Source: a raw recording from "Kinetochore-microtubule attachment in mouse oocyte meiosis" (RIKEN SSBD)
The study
The authors ask how the stability of attachments between kinetochores and microtubules is regulated during meiosis I in mouse oocytes, looking at Aurora B/C kinases and the phosphatase PP2A.

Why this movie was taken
It is one of several recordings of oocytes expressing different PP2A regulatory subunits (B56, B55 or PR72), each fused to three mEGFPs. Here the subunit is B56, according to the folder name. No drug or other treatment is recorded. Left panel, confocal fluorescence: green is the B56 fusion, magenta is H2B-mCherry (chromosomes), a maximum projection of 17 planes 1.5 µm apart, so depth is lost. Right panel: transmitted light, middle plane only. The field is 30 µm wide. There are 66 frames, about 15 min apart, from 0 to 975.9 min; 4 are missing and black. The stage at the first frame is not recorded. Jumps of the whole field are probably the microscope re-centring on the chromosomes. Images are smoothed, with gamma 0.8 and one fixed contrast per channel, so weak green may be mostly background. Bleaching is uncorrected. The recording was not chosen for what it shows.

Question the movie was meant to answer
Where is the B56 fusion in the oocyte, relative to the chromosomes, and does this change over time?

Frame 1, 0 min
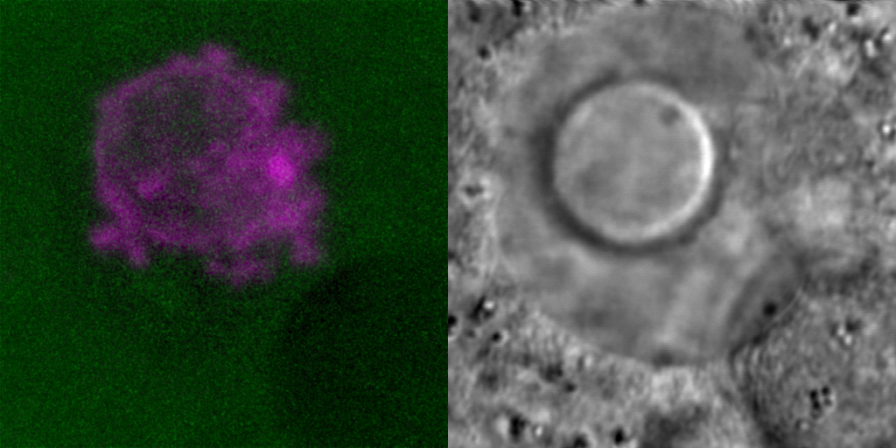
This is a fully grown mouse oocyte still arrested in prophase I, before nuclear envelope breakdown. Transmitted light shows an intact, smooth germinal vesicle about 20 µm across within granular cytoplasm, holding a nucleolus of roughly 10 µm. H2B-mCherry marks chromatin wrapped around that nucleolus and extending into the nucleoplasm as irregular lobes, with one dense clump that is probably heterochromatin. It has not yet condensed into separate bivalents.

When Cdk1 is activated, such an oocyte normally dissolves its nucleus, condenses 20 bivalents and builds a spindle without centrioles. Kinetochores then capture microtubules, homologues separate, and half are expelled into a polar body. Aurora B/C phosphorylates kinetochore proteins and loosens attachments, while PP2A opposes it. In other work, BubR1 recruits PP2A-B56 to kinetochores and shugoshin to centromeres, where it also protects cohesin (PMC7072534). The movie asks whether and when the B56 fusion concentrates there.

At present the B56 fusion is mainly cytoplasmic: its diffuse signal is roughly a quarter to a third weaker over the nucleus than in the surrounding cytoplasm, and it forms no clear foci on chromatin. The true nuclear level is probably lower still, because the projection adds cytoplasm above and below. The signal also falls over a rounded body that presses against the nucleus. This is probably an inclusion, such as a vacuole or droplet, that lacks the fusion, so at least some of the diffuse signal comes from the fusion in this cell.

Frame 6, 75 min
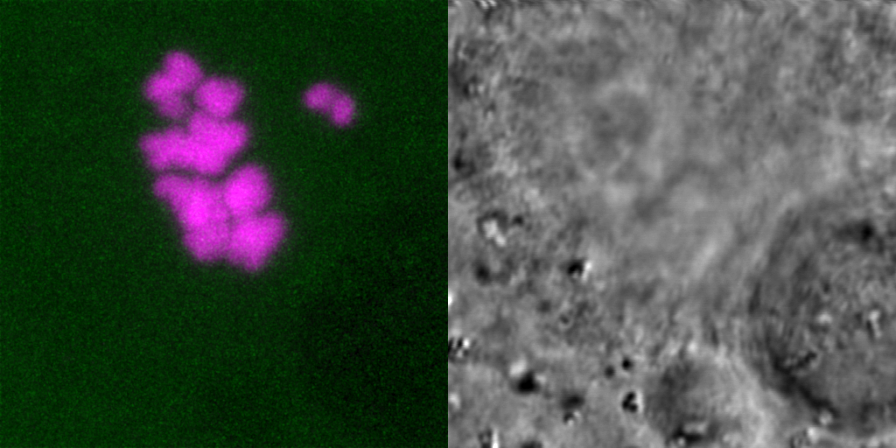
The oocyte has entered meiosis I. Its nuclear envelope and large nucleolus broke down within the first 15 minutes: the smooth germinal vesicle gave way to granular cytoplasm, with only a small, faint ring left where the nucleolus had been. This implies Cdk1 activation, which probably also drove the chromatin to condense, as the H2B-mCherry lobes drew together into a bright mass about 10-12 µm across.

By 75 minutes that mass has resolved into thick, knobbly bodies, probably bivalents overlapping in projection, in a band about 15 µm long. One two-lobed body, perhaps a bivalent, lies several micrometres away. Microtubules are not labelled, but a growing spindle probably spread the chromosomes, and the granule-poor cytoplasm around them fits this. In other mouse oocytes, stable end-on attachments take hours more, so this band need not mean biorientation.

The B56 fusion has entered the former nuclear region, as expected once the envelope is open: the dip there is gone at 15 minutes, and the level on and beside the chromosomes is now at least that of the surrounding cytoplasm. It still shows no foci on chromosomes. Its diffuse cytoplasmic signal is slightly weaker overall, possibly through bleaching, and bright H2B could hide faint kinetochore signal.

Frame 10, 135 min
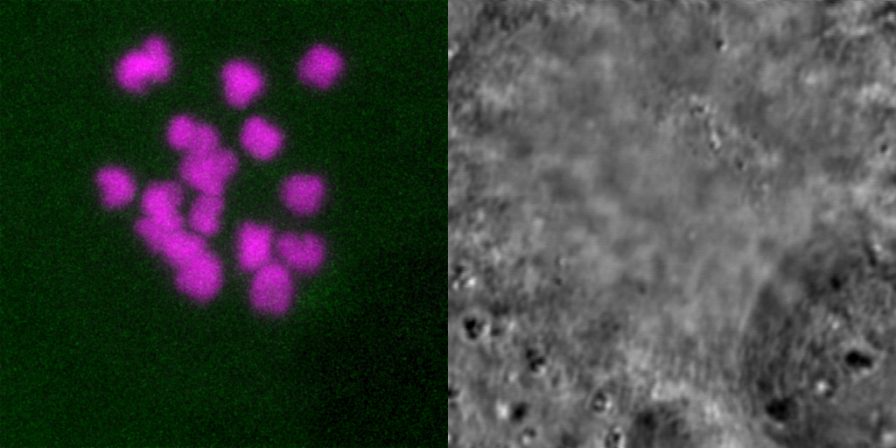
The bivalents are separating from one another and spreading outward, as expected early in prometaphase I. The compact band, about 9 by 15 µm, begins to loosen at its edges by 90-105 minutes, and by 135 minutes its chromosomes cover roughly 17 by 19 µm, with many bodies 2-3 µm across standing alone. The two-lobed outlier now looks much like them, supporting its reading as a bivalent; its rounder outline may just be a turn in projection.

In other mouse oocytes, a growing ball of microtubules pushes chromosomes to its surface, partly through chromosome-bound kinesins, before they gather into a belt around the spindle. That is probably happening here, though a turn of the group could also widen its projection. The bivalents have formed no plate or clear belt, so biorientation looks distant.

The B56 fusion still forms no foci on the chromosomes, even the well-separated ones, where overlap hides less. Weak kinetochore binding could still be masked by H2B or background.

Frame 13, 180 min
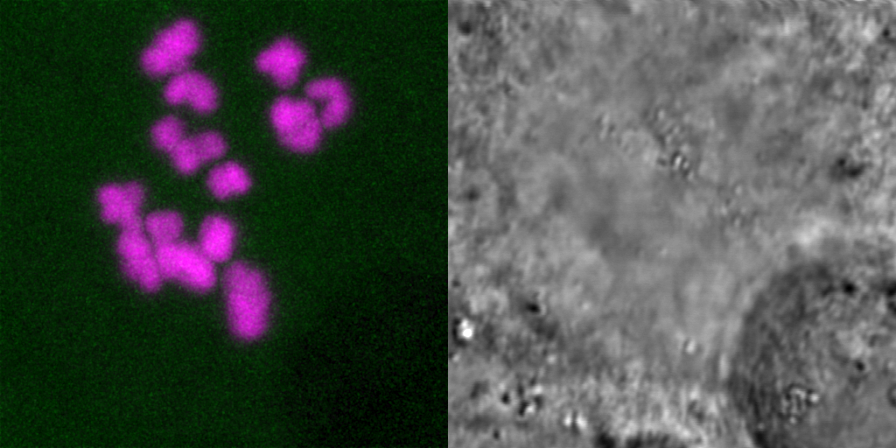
The oocyte is still in prometaphase I, and its bivalents are moving past one another rather than spreading further. Separate bodies shift by a few micrometres over the 45 minutes: two on one flank come to overlap by 180 minutes, while a tight group at the opposite edge partly resolves. The set now covers about 17 by 21 µm as a loose, uneven arc. It could be an early chromosome belt seen obliquely, but in projection this is a guess.

Bivalent shape is also clearer. One body that looked round becomes a horseshoe by 150 minutes and keeps that form, and others look bent or V-shaped. This fits homologues joined at chiasmata, with the change coming from turning or from microtubule forces on the kinetochores. No plate or shared orientation has appeared, so biorientation is not evident.

The B56 fusion remains diffuse, with no foci even on isolated, clearly outlined bivalents.

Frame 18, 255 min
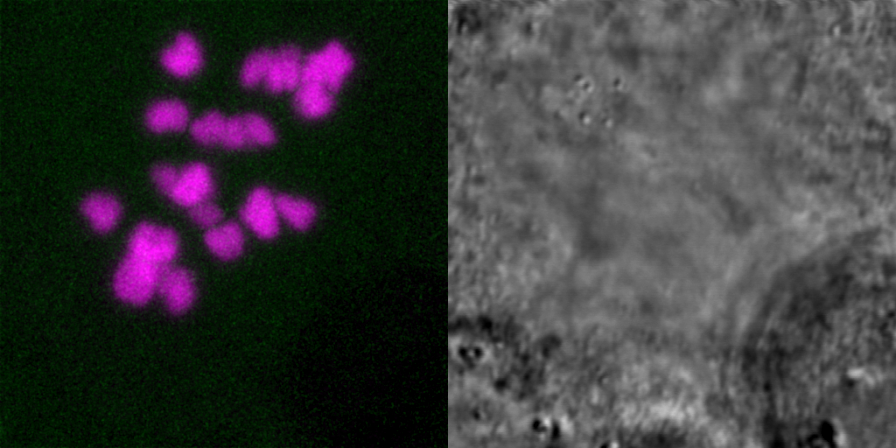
The oocyte remains in prometaphase I about four hours after nuclear envelope breakdown, with its bivalents still changing neighbours and no plate forming. One bivalent moves several micrometres across the group by 210 minutes and settles beside another, where it stays. A crowded cluster on the opposite flank tightens until 225 minutes, then is partly broken up by 255, leaving one bivalent isolated. Overall spread remains similar, at about 18 by 19 µm.

Such exchanges probably reflect microtubules and motors pulling on kinetochores through short-lived or lateral attachments, which Aurora B/C would help keep unstable. Turning of the spindle could add to them in projection. The uneven arc has become scattered short rows, so the earlier guess of an oblique belt gains no support.

The B56 fusion still forms no foci. Its diffuse signal is clearly dimmer by 255 minutes, through bleaching, a change in focal depth or protein loss, which this movie cannot separate.

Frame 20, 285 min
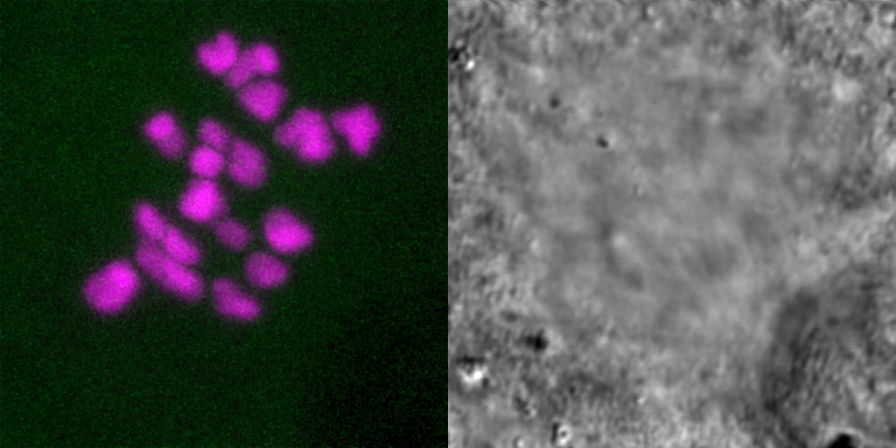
The bivalents have separated from their crowded clusters, and some now look stretched along a similar direction, possibly the first hint of a shared spindle axis. The dense group on the lower flank opens into a chain by 270 minutes and by 285 minutes resolves into narrow bodies lying side by side. A round bivalent at the group's margin also becomes two-lobed with the same tilt. Opposing pull on homologous kinetochores could cause this, with chiasmata holding the pairs together, but turning or neighbours overlapping in projection could look similar. Most other bivalents stay round or V-shaped, and the set still covers about 19 by 20 µm without a plate, so this remains prometaphase I.

The B56 fusion may be starting to collect on chromosomes: about five faint specks lie on bivalents at both 270 and 285 minutes, a density not found in the cytoplasm around them. Several sit near bivalent edges, as kinetochore or centromere binding might, but they are close to noise and only a few bivalents carry one. The diffuse signal looks slightly stronger than at 255 minutes, suggesting that the earlier dimming was not bleaching or protein loss alone and partly reflected focal depth.

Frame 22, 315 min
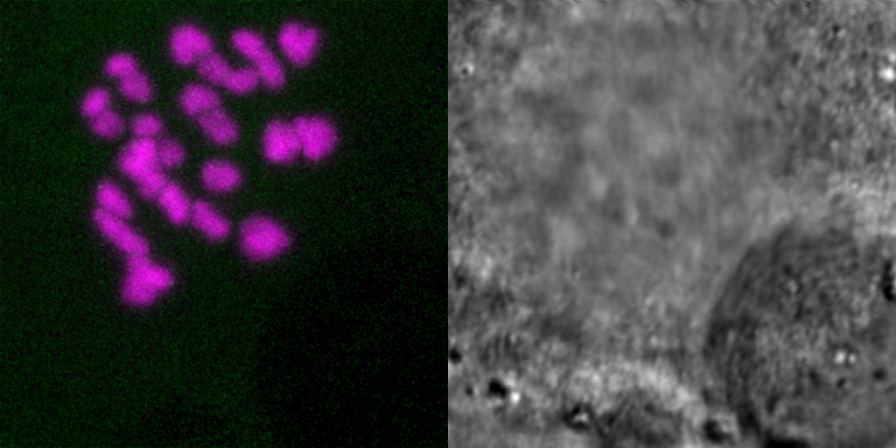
The bivalents are increasingly taking up a common orientation, which strengthens the hint of a shared spindle axis. By 300 minutes several long bodies lie side by side on the lower flank, and by 315 minutes roughly half a dozen narrow or two-lobed bivalents, across much of the group, tilt the same way. Opposed pull on homologous kinetochores would produce this, although lateral attachment along aligned microtubules could too. Alignment is partial: a bent bivalent, two round ones in contact and an end cluster do not conform, and the set still covers about 17 by 19 µm with no plate. This fits late prometaphase, with congression still to come.

A few faint B56 specks again lie on or at the edges of bivalents, about four at 300 minutes and six at 315, while the cytoplasm has almost none. This favours weak local binding over noise, although most bivalents, including several aligned ones, show none. The diffuse signal has dimmed again. It is nearly absent over the rounded, granular body now further into view, which is probably an inclusion that holds none of the fusion; this supports much of the oocyte's haze being genuine.

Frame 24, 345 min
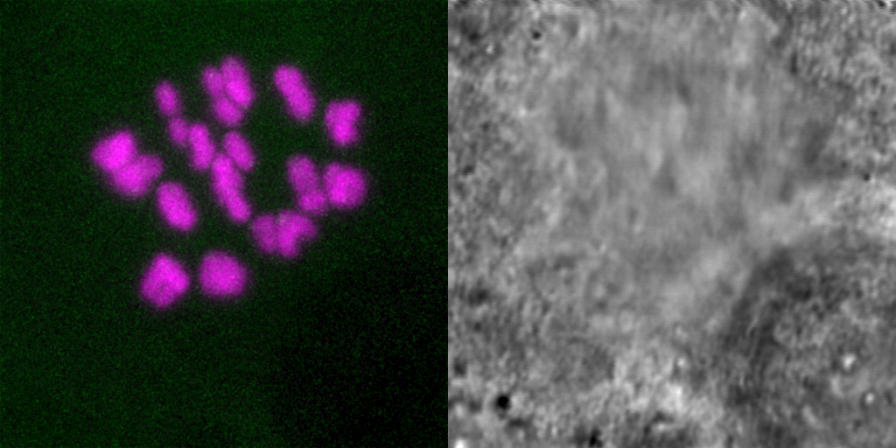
More bivalents now lie along a shared axis, supporting the earlier reading that a bipolar spindle is organising them. At 330 minutes about ten narrow bodies tilt alike, and by 345 minutes many, especially in the middle, still run nearly parallel but along a steeper line. Such a collective change suggests that the spindle, or the whole oocyte, turned. The granule-poor region shows faint streaks in roughly the same direction, possibly spindle fibres.

Marginal bivalents lag: several remain round, bent or paired, so they may lack opposed pull or be seen end-on. Neighbours are still being exchanged, and the set spans about 18 by 17 µm, including along the shared axis. Without a plate, this is still late prometaphase; alignment has progressed faster than congression.

The B56 fusion forms hardly any specks at 330 minutes, but about seven lie on bivalents at 345, one of them distinct. Their coming and going from frame to frame leaves kinetochore binding possible but weak, and depth or noise could decide which ones show. Its diffuse signal has recovered slightly since 315 minutes, again arguing against bleaching as the sole cause of dimming.

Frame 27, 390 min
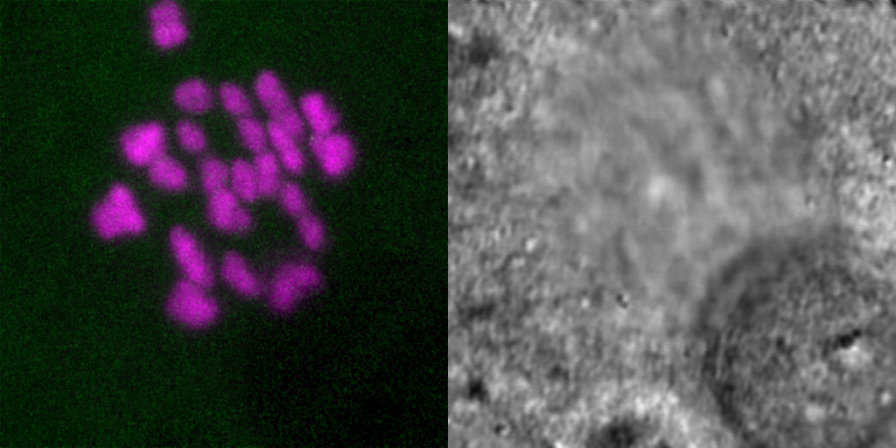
The oocyte remains in late prometaphase, with its spindle keeping many bivalents parallel but not gathering them at an equator. Narrow bodies retain their shared tilt; some appear as two lobes joined end to end, as expected of homologues pulled apart but held by chiasmata. A central group that overlaps at 375 minutes opens into short neighbours by 390, so positions are still changing.

A two-lobed body, probably a bivalent, now lies about 5 µm beyond the main group, roughly along the shared axis. It may sit near a spindle pole, attached mainly to that side. It was absent there at 360 minutes, but that spot was at or beyond the field's edge at 375, so its path is unknown; it may also have entered the imaged depth. The others still span about 17 by 17 µm, six hours after envelope breakdown, which is probably slow congression.

The B56 fusion is again mostly diffuse. Only one or two specks per frame lie on the bivalents, fewer than at 345 minutes and hard to separate from noise, and the isolated body carries none.

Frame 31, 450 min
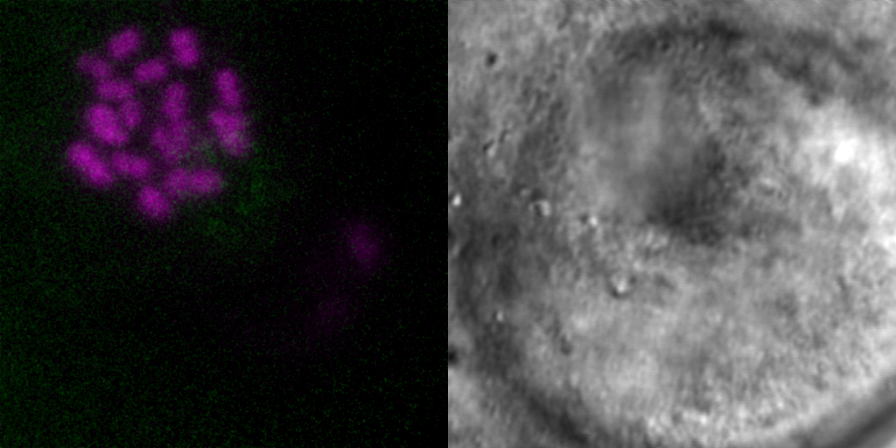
The oocyte has very probably entered anaphase I, separating its homologues between 435 and 450 minutes. Until 420 minutes the bivalents stay mostly parallel, several stretched into end-to-end lobes, consistent with continued opposed pull. They are still large bodies at 435 minutes, with one detached on the lower flank and no plate visible in this view. By 450 minutes the main group has become about 20 shorter, smaller bodies across about 13 by 13 µm, its H2B area reduced by roughly 40%, while dim H2B lies about 16 µm away. Homologues parting into two sets would produce both changes at once. Loss of some bivalents from the imaged depth could contribute, since H2B and B56 dim together before this, probably through depth or scattering by the rounded body, which has moved across one flank of the group. That body lies within the oocyte's outline, so it is more likely an inclusion than another cell.

The B56 fusion gathers as a faint patch beside the chromosomes at 450 minutes, on the side facing the distant H2B. It is probably collecting at the spindle midzone, where PP2A-B56 acts with KIF4A in other cells (PMC7108865). The chromosomes carry no foci in the dimmer frames, where weak ones could not be detected.

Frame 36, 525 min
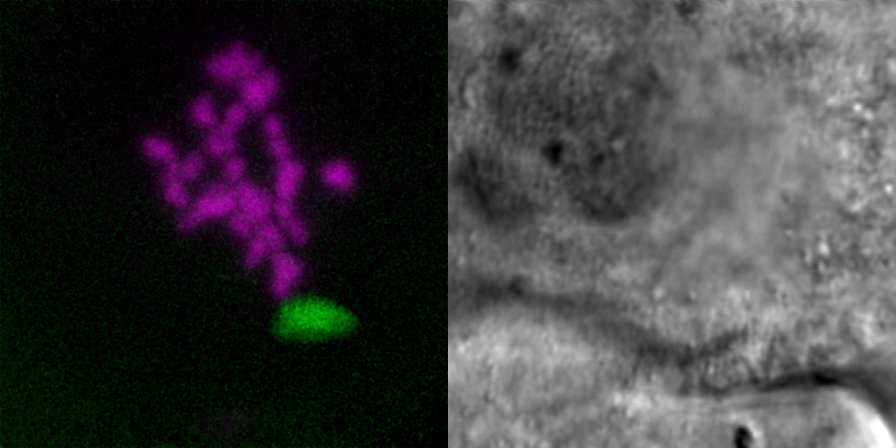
The oocyte has completed anaphase I, and the B56 fusion now has a strong, clear localisation: the midzone between the separated chromosome sets. At 465 minutes one H2B-mCherry set is a compact disc about 10 µm across, with another set some 25 µm away and a rounded B56 patch, about 4-5 µm across, between them.

By 525 minutes the patch is brighter and flattened, about 6 by 3 µm, near a cell boundary, as expected of a midbody between oocyte and polar body. In other cells, PP2A-B56 works with KIF4A at the anaphase central spindle (PMC7108865); something similar may happen here.

The compact set persists until 495 minutes, then opens by 525 into slender chromosomes spread over about 17 µm, with no nucleus evident. In other mouse oocytes a brief interkinesis, in which chromosomes partly decondense, precedes meiosis II (PMC6680117), and the compact disc probably corresponds to it. This is probably the oocyte's set entering meiosis II as a new spindle forms, though which cell holds it is not certain. No B56 foci appear on chromosomes, but so little diffuse signal is recorded in these frames, probably because of depth, that weak ones would be missed.

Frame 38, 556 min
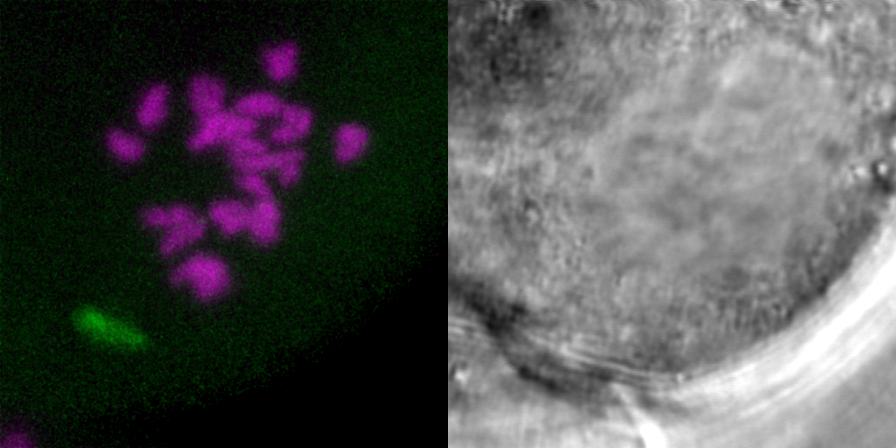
The chromosome set is now in early prometaphase of meiosis II, with chromosomes probably being spread by new spindle microtubules, although these are unlabelled. The slender, crowded chromosomes become shorter, thicker bodies, first grouped within about 11 by 15 µm at 540 minutes, then scattered over about 17 by 17 µm by 556, several standing alone. They lie in granule-poor cytoplasm near the cortex, and no nucleus has re-formed, as expected of an oocyte going directly from one meiotic division to the next. The broad curved margin and bright layer outside it, probably zona pellucida, make it likelier that this set belongs to the oocyte. Dim H2B beyond the patch is probably the polar body's set.

The B56 patch narrows to about 5 by 1.7 µm, dims and separates from the chromosomes, fitting a compacting midbody, though a change of viewing angle could contribute. Diffuse B56 recovers and stops at the oocyte's edge, so it is largely genuine and its earlier dimness was not simply bleaching. The chromosomes still show no B56 foci.

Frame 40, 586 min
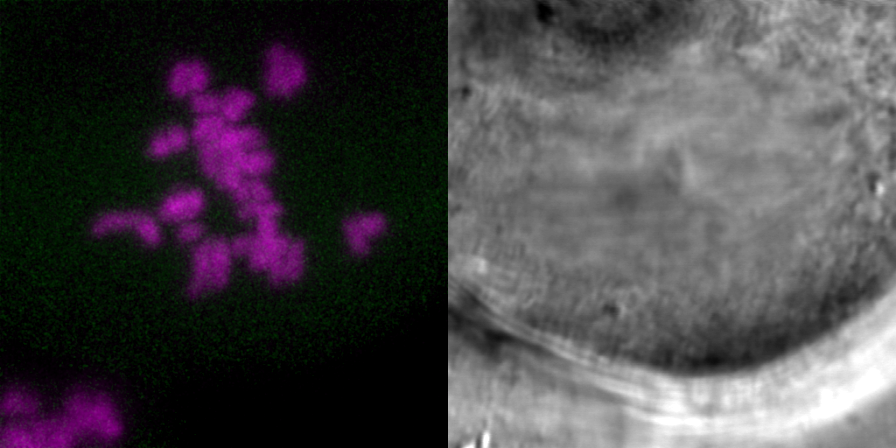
The oocyte is advancing through prometaphase II, and its chromosomes may be starting to gather at a spindle equator. They form two crowded groups with two distant outliers at 571 minutes; by 586 many occupy an uneven row about 12 µm long and 4 µm wide, with several still off it. Faint streaks in the granule-poor cytoplasm run roughly across this row, as spindle fibres might. Microtubule capture and chromosome motors probably drive this gathering, but turning of the spindle could also narrow the group in projection.

The polar body is now better identified: at 571 minutes a rounded body beneath the oocyte's edge contains H2B-mCherry, and by 586 more of its lobed chromosome mass is in view. This supports the spread set belonging to the oocyte.

The B56 midbody patch is gone from view, with only a speck at the field's edge at 571 minutes. It may have moved out of the field or depth, or dispersed. The remaining B56 is dim and diffuse, without foci on chromosomes.

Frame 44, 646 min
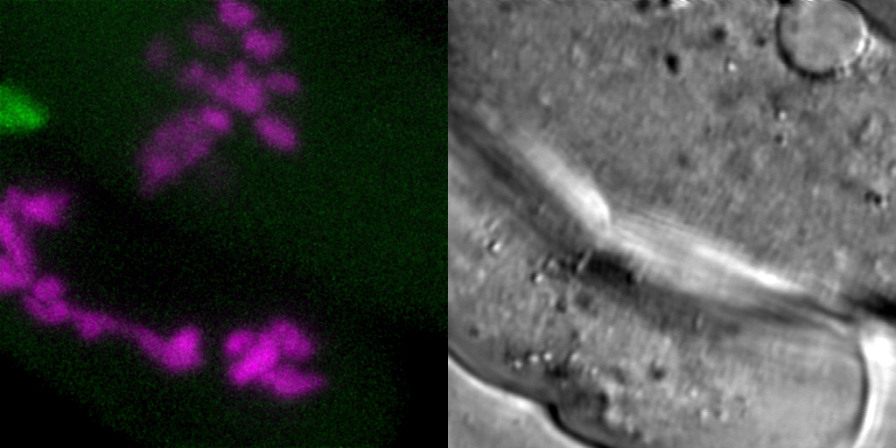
The oocyte's chromosomes gather further in prometaphase II but do not form a plate. By 601 minutes the far outlier is no longer separate, and short bodies, many lying crosswise, fill an uneven belt about 9 by 16 µm, probably as sister kinetochores capture microtubules. Instead of tightening, the belt is broader at 616, and one chromosome stands off it at 631. By 646 the set is dimmer and partly outside the field, so congression can no longer be judged.

The polar body now shows its own condensed, lumpy chromosomes strung out over about 21 µm, with no nucleus, suggesting it lacks a well-focused spindle. The bright layer earlier called probable zona pellucida lies, at least partly, between oocyte and polar body, so it is more likely their interface.

The B56 patch returns at 631 minutes near that interface and is bright by 646, supporting a persistent midbody that had left view rather than dispersed. Diffuse B56 also recovers, with the change in depth. Neither chromosome set carries B56 foci.

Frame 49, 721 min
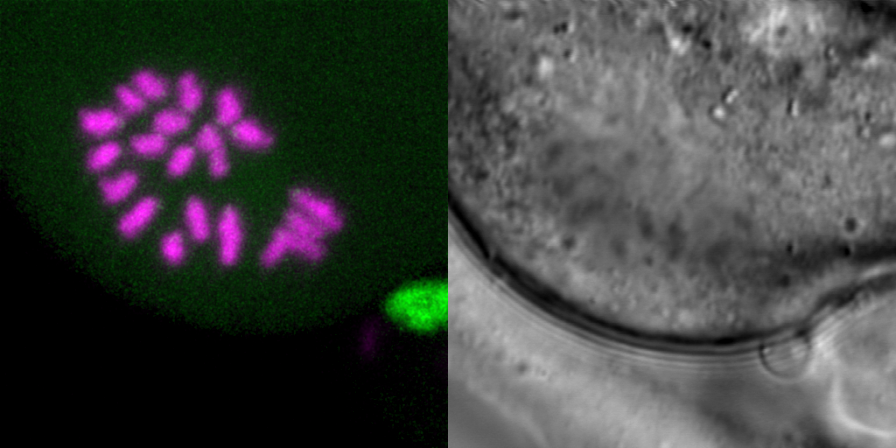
The B56 fusion has now assembled into distinct foci on the oocyte's meiosis II chromosomes. A few appear from 676-691 minutes, about 16 are visible at 706 and 20 at 721, and the surrounding cytoplasm has almost none. Most well-separated rods carry one at a single tip, where mouse centromeres lie, so the fusion is very probably binding centromeres or kinetochores. In other work Sgo2 recruits PP2A-B56 to oocyte centromeres, protecting cohesin, while BubR1 brings it to kinetochores (PMC7072534); this movie cannot tell which acts here. Stronger B56 and H2B signals in these frames suggest a better depth, which may help the foci show, so the start of binding could be earlier.

The oocyte remains in meiosis II with condensed, unseparated chromosomes and no nucleus, and is probably in late prometaphase. By 721 minutes about 20 rods, the number expected of sister pairs, form an open rosette about 13 by 18 µm. Peripheral rods point roughly radially with their B56 tips facing inward, as if the spindle holds centromeres toward its axis and pushes arms out. This could be a loose plate seen along the spindle axis, with one crowded group still off to the side, though projection cannot exclude chromosomes spread over the spindle surface.

The midbody still holds the brightest B56 at the oocyte-polar body junction, a disc about 5.5 by 2 µm at 691 minutes. It looks thicker at 721, perhaps through turning.

